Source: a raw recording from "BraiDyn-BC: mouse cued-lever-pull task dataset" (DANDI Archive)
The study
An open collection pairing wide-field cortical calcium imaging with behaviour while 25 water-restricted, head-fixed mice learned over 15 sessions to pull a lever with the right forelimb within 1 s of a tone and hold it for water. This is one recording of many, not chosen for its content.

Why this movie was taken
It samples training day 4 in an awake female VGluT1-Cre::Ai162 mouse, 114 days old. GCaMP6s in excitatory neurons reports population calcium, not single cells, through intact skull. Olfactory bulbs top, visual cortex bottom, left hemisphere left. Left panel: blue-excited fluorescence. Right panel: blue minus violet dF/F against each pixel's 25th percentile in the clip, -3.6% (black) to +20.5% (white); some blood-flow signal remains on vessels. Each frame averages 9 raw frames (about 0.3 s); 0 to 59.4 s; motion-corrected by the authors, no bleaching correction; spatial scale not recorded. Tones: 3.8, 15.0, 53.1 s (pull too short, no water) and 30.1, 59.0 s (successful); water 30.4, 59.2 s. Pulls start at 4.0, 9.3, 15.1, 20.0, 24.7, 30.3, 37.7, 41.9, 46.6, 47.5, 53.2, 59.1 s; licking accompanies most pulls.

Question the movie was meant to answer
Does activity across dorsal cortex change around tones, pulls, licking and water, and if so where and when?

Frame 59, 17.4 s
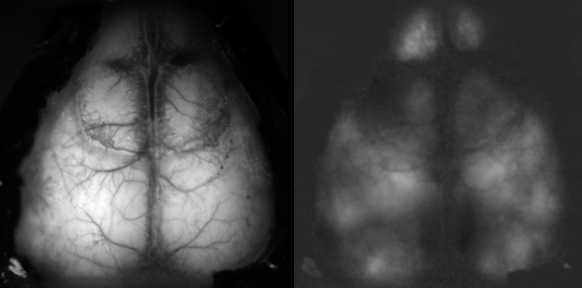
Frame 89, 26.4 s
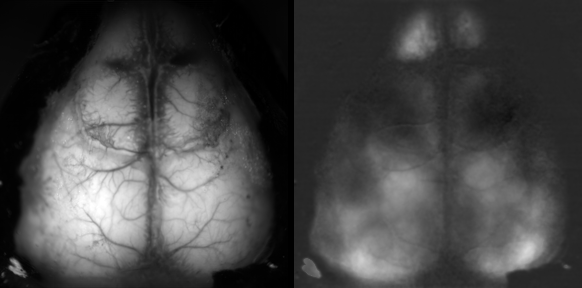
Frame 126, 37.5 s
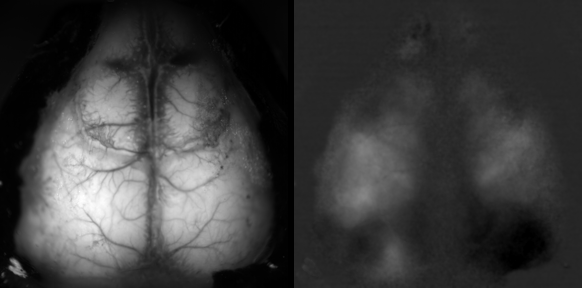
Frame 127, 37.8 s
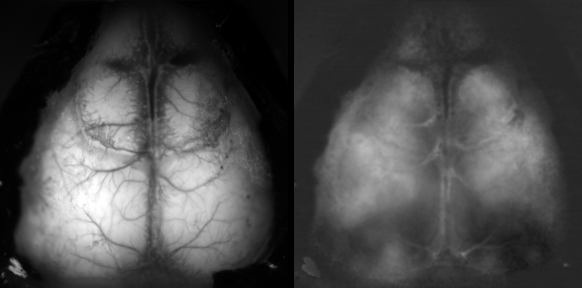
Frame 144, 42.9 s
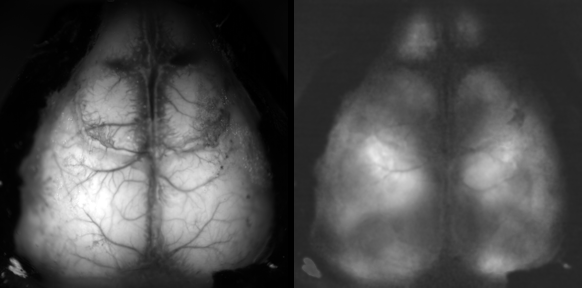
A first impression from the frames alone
Medial and anterolateral frontal cortex trade places between pull and release. During pulls, anterolateral frontal cortex is high while paired pockets beside the midline stay comparatively low (4.8, 9.9, 15.0, 25.2, 32.1 s). After release the relation reverses: medial frontal strips stay raised or near reference while lateral frontal cortex is dark (17.4, 26.4, 49.2 s, faintly on the left at 35.4 s). The notes treat frontal cortex as simply fading first. In mice, medial frontal cortex includes vibrissal motor areas and anterolateral frontal cortex is linked to licking. Inference: the reversal may mark a switch from lick/pull control to whisking, matching the post-release bulb and probable whisker-cortex peak with an independent motor-side sign.

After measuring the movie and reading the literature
Two frontal areas fade unequally after lever pulls
In this one-minute clip the outer front of a mouse's cortex is brighter than a strip nearer the midline during lever pulls, and on the left the order flips afterwards; the flip is not consistent on the right side, across sessions or between the two mice, and whether it relates to whisking could not be tested.

The test that would decide the whisking idea, whisker video or airflow against the frontal traces, cannot be run on this clip, and the available proxies disagree with one another. That interpretation is therefore unsupported, not disproved.

What is seen: frontal cortex is not uniform around a pull. In the main movie, on the left, anterolateral cortex exceeds medial during the pull and medial exceeds anterolateral 0.6-2.1 s after release in 9 of 10 pulls (post-release p = 0.001). On the right the pattern holds in 8 of 10, but the post-release excess is small and not significant (p = 0.116). Mean differences go from -2.21 to +1.36 left and -3.35 to +0.31 right. Vessel masking, sinus regression and raw blue fluorescence keep the sign; diffuse blood-flow residue remains possible without violet data.

'Trade places' is too strong. Medial cortex is itself raised during pulls and falls afterwards; anterolateral starts higher and falls further, dropping below reference after only 4 of 10 pulls on the left and 3 of 10 on the right. Z-scoring removes nearly all of the pull-phase contrast, so that half is mostly amplitude. The medial delay, 0.45 s left and 0.35 s right, is near the frame interval.

Repetition is limited to two mice. Anterolateral dominance during pulls recurs in all three other pull movies. The reversal recurs in one, another mouse (7 and 5 of 7 pulls), but not reliably in the same mouse on day 2 (6 and 5 of 10) or day 10 (5 and 4 of 10). Medial decay is not slower in the other mouse or on day 10. A mouse without pulls or licks shows large medial-anterolateral swings too, though reversals after anterolateral peaks are rarer, 4 and 5 of 19.

Against whisking: bulb correlation is positive on days 2 and 4 but negative on day 10 and in the other mouse. In its favour, per-pull differences follow barrel signal on day 2 (0.73, 0.81) and bulb weakly in the main movie; neither generalises. Anterolateral activity also reaches about 10-13% near 24 s and just before 53 s without recorded licks or pulls.

The source text reports fast MOs recovery and slower MOp and somatosensory recovery in one session; Fig. 7c's caption suggests maps that may show more. Separate premotor areas are already described (PMC7617973), with distinct time courses in a licking task (PMC8285666). What remains is a descriptive offset difference in some sessions, most simply read as ordinary motor-area heterogeneity.

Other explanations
1) Lick/pull-to-whisking switch (about 8%). Decisive test (whisker video, airflow, last-lick regression) cannot be run here. Proxies: medial minus anterolateral correlates with bulb in main (0.59/0.44) and day 2 (0.50/0.25) but negatively on day 10 (-0.25/-0.46) and in the other mouse (-0.59/-0.57). Per-pull relation to bulb: main rho 0.59/0.62 (p 0.07/0.05), day 2 0.35/0.54, day 10 0.07/-0.08, other mouse -0.64/-0.75. To barrel: main 0.21/0.05, day 2 0.73/0.81 (for the idea), day 10 -0.04/-0.25, other mouse -0.36/-0.43. Adding bulb to anterolateral lags does raise main R2 (0.74 to 0.83, 0.82 to 0.86), but adds little or nothing once limb and barrel are in (0.88 to 0.88, 0.91 to 0.90); day 2 left gains 0.75 to 0.78. Anterolateral reaches 12.1/12.6% near 24 s and 9.6/10.1% just before 53 s with no recorded lick contact or pull: preparation possible, pure lick signal unlikely.
2) Blood-volume residue or subtraction undershoot (about 15% as main cause). Vessel masking, sinus regression and raw blue keep the sign, but raw blue is itself blood-sensitive; without violet data diffuse residue is not excluded. 
3) Delayed copy of anterolateral activity (about 5%). Lags alone gave R2 0.74/0.82, below models with other areas. These, with about 2% unassigned, complete the list.

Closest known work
Nearest, opened: PMC12307678 (same dataset, unequal recovery of MOs versus MOp and somatosensory cortex around pulls; does not split frontal cortex medially/laterally or align to release). PMC7617973, opened: structural, functional and behavioural evidence for separate ALM, anterior M2 and posterior-medial M2; no release time course in passages read. PMC8285666, opened: wide-field and electrophysiology with distinct wM2, ALM and tongue/jaw M1 time courses in a whisker-to-delayed-lick task; differs in task and epoch. PMC5196025, opened: wM1 about 1 mm anterior, 1 mm lateral of bregma, stimulation evokes whisking; authors note that the region is also implicated in orienting and licking. PMC9671502, opened: wide-field activity preceding self-initiated pulls and licks; fits pre-pull transients, not the reversal. PMC9247711, abstract only: medial A24b/M2 axons associated with licking, against medial = whisking. PMC5723385 not openable. Left as new: only a descriptive medial-anterolateral offset difference, in some sessions.

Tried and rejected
Could processing create it? No projection is involved (2-D wide-field), though light from depth is summed and scattered between nearby discs. Nine-frame averaging (0.3 s) cannot make opposite signs in two places, but half-decay delays of 0.35-0.45 s are near its limit. Excerpting matters: one minute of a 30-minute session, 7-11 pulls per movie; the 25th-percentile zero is clip-specific. Display scaling was undone before measuring. 
Results against the finding: z-scored pull contrast near zero; right side p = 0.116; absent on day 10 and unreliable on day 2; day 10 post value lies below rest (left -0.31 versus +0.20, right -0.73 versus +0.25) and its left change is not significant (p = 0.109). In AL-peak-aligned analysis the main-movie right side stays negative (-0.63) and reversals fall to 7 and 5 of 12. Pull-free awake movie has medial-anterolateral swings of -8.6 to 7.5, anaesthetised -3.4 to 8.7 on the left, so large swings are not unique to pulls, yet reversals after anterolateral peaks are rarer there. ROIs were chosen in the main movie after viewing it, which favours that movie; placement in other mice was by midline offset.

